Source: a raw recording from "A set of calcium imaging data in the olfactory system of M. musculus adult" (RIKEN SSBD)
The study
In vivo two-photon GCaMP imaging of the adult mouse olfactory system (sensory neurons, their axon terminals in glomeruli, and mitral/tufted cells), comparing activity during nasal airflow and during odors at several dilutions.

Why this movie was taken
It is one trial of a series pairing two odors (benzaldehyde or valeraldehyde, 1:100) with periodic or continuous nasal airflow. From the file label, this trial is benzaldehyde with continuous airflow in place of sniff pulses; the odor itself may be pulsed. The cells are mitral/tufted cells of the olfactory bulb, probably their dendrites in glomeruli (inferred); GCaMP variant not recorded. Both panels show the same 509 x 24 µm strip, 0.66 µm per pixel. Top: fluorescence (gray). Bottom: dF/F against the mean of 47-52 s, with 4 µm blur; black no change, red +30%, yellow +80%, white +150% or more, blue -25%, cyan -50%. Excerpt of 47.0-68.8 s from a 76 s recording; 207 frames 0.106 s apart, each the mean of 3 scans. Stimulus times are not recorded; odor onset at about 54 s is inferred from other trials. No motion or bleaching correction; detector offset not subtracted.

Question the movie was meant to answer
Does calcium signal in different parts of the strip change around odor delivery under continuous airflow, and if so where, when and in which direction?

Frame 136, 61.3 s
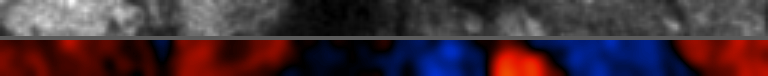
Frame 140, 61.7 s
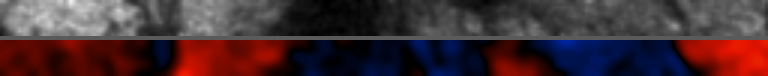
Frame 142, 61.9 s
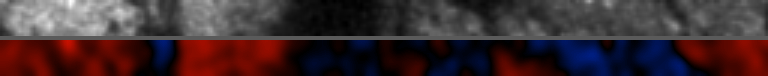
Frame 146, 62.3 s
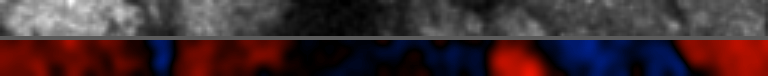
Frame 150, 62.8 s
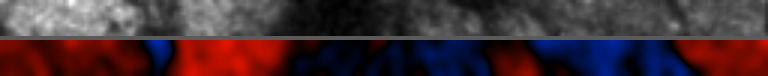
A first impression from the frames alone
Excitation returns and holds for seconds after the pulse train, only in two separated glomeruli. Seen: the leader falls to about 11-14% above its mean by 61.3 s, then climbs in irregular steps to about 33-41% by 67-69 s. The delayed responder goes from near its mean or 8-12% to 20-34%. The leader across the gap, which answered the odor most strongly late in the train, stays at or below its mean, and the far-end glomerulus drifts lower. A lingering odor tail should decay, and in the order of evoked strength, yet this signal falls and then grows again. The earlier notes report the same late rise in the same two patches in the repeat benzaldehyde trial, and swapped roles of the two leaders after valeraldehyde. Inference: this could be an odor-specific persistent state, such as slow tufted-cell depolarization, changed sensory responsiveness to steady airflow, or release from inhibition. It could also be slow re-release of odor, or of a metabolite, from the mucosa.

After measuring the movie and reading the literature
Two spots regain activity after odor ends
In both trials with benzaldehyde and steady airflow, calcium in two separate spots of a mouse's olfactory bulb partly fell when the odor pulses stopped and then climbed again until the clip ended about eight seconds later, while a spot that had answered the odor more strongly stayed quiet.

What causes this after-response could not be tested: there is no axon-terminal imaging, no blank, no airflow stop, no z-stack, and the excerpt ends at 68.8 s of 76 s. What follows is first what is seen, then what is inferred.

Each glomerulus collects the input of one odorant receptor and passes it to mitral and tufted cells. Benzaldehyde pulses drove several of them until about 60.6 s. In 2 of 2 trials with continuous airflow, activity then fell and regrew in two separate glomeruli and nowhere else in the strip. In the main trial the leader beside the bright patch (L1) went from +118% to about +26% and back to +62%; the delayed responder (D) from +126% to +21% and back to +58%. The other leader (L2), evoked at +175%, stayed near -4%. The smooth course is almost the same in the repeat (r 0.94, 0.91); the reader's irregular steps are not. In the single periodic-airflow trial both regrow more weakly, and L2 stays elevated too.

Image motion does not explain this: lateral drift is at most 0.56 micrometres, and shift plus defocus terms account for at most 2 points. Frame averaging, blur and display scaling could change sizes, not make a rise in two places. The excerpt does hide when it peaks or ends.

Odor specificity holds for D: elevated late in 3 of 3 benzaldehyde and 0 of 3 valeraldehyde trials. It holds only in part for L1, which after valeraldehyde undershoots and then also climbs, to +7 to +30%. L2 holds +45 to +64% after valeraldehyde.

The inferred account is a lasting, glomerulus-specific excitation plus a shorter suppression. Against it, D shows no matching recovery after valeraldehyde, so its excitation may itself grow. A simple fading odor tail fits poorly because the signal grows; a late metabolite is not excluded, and the rank test on seven patches was inconclusive. Raised airflow sensitivity is unlikely in D, whose airflow-locked modulation fell from 23 to 5%. But this locking also fell after valeraldehyde, from 27 to 16%, without elevation, which weakens any claim of a special uncoupled state.

Odor-specific activity after odor is already known in mouse glomeruli: PMC13066794 reports it, with an inverted pattern. What remains is the fall-then-regrowth in glomeruli the odor had excited, in one strip of probably one animal. The 2013 afterimage paper and the likely source paper could not be opened, and either may already show it.

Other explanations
1. Re-released odor or a metabolite as sole cause, about 30%. For: odor-specific, and a metabolite with other receptor tuning could grow late. Against a plain decaying tail: the signal grows, and L2 and Far, evoked more strongly, end at -4% and +19%. The rank test across seven patches is weak: evoked versus late rho 0.36, 0.25, 0.64 in benzaldehyde trials, none significant, so a partial relation to evoked strength is not excluded.
2. Raised airflow sensitivity, about 8% for D and L1. Against: in the one periodic benzaldehyde trial, airflow-locked modulation falls in D (22.7±0.6 to 5.4±1.1%) and L1 (17.1±0.8 to 12.6±1.3%) while the mean is up. It would fit L2 (16.2±0.7 to 33.3±0.6) and Far after valeraldehyde (22.3 to 77.6).
3. Depth drift, about 5%. For: a dark strip beside L1 falls steadily (-33%, -42%; -17% periodic), and no z-stack exists. Against: shift plus defocus terms explain at most 2 points, and once detrended the strip does not follow L1 (r -0.15, 0.07); with D r is 0.29, 0.08, and 0.43 in the periodic trial.
4. Bleaching, saturation, display scaling, duplicates: under 2%.
5. Slow indicator decay: cannot make a rise.

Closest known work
Nearest opened: PMC13066794 (passages). Mitral/tufted glomerular dendrites in mice, 5 s odors; odor-specific OFF activity lasts seconds and, with repeated odor, up to a minute; ON and OFF patterns are anticorrelated. Same: post-odor, odor-specific glomerular activity. Differs: here two strongly ON-excited glomeruli regain excitation after a partial fall, under controlled airflow (inferred). What is left as new is this fall-then-regrowth course.
PMC3761593 (Patterson et al. 2013, odor afterimage; not available): the title states persistence; it may already show such traces.
Matsumoto et al. 2009, odor-induced persistent discharge of mitral cells: not opened, seen only as a reference in PMC8059884.
PMC8059884 (passages): glutamate onto mitral/tufted dendrites shows prolonged increases that return slowly after odor offset; regrowth is not described in the passages read.
PMC3578271 (passages): juxtaglomerular neurons with transient OFF responses; other cells.
PMC13116878 (passages): glomerulus-specific basal and airflow-driven activity; not post-odor.

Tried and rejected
Irregular steps as real events: not reproducible. L1's climb as benzaldehyde-specific: it also climbs after valeraldehyde. Increased airflow response as cause in D and L1: modulation falls. Shift, defocus, saturation, repeated frames. Claim that the late pattern is unrelated to evoked strength: not shown, seven patches are too few. Tail fits: unstable, unused. The 'early' standard errors in a check are undefined and unused.

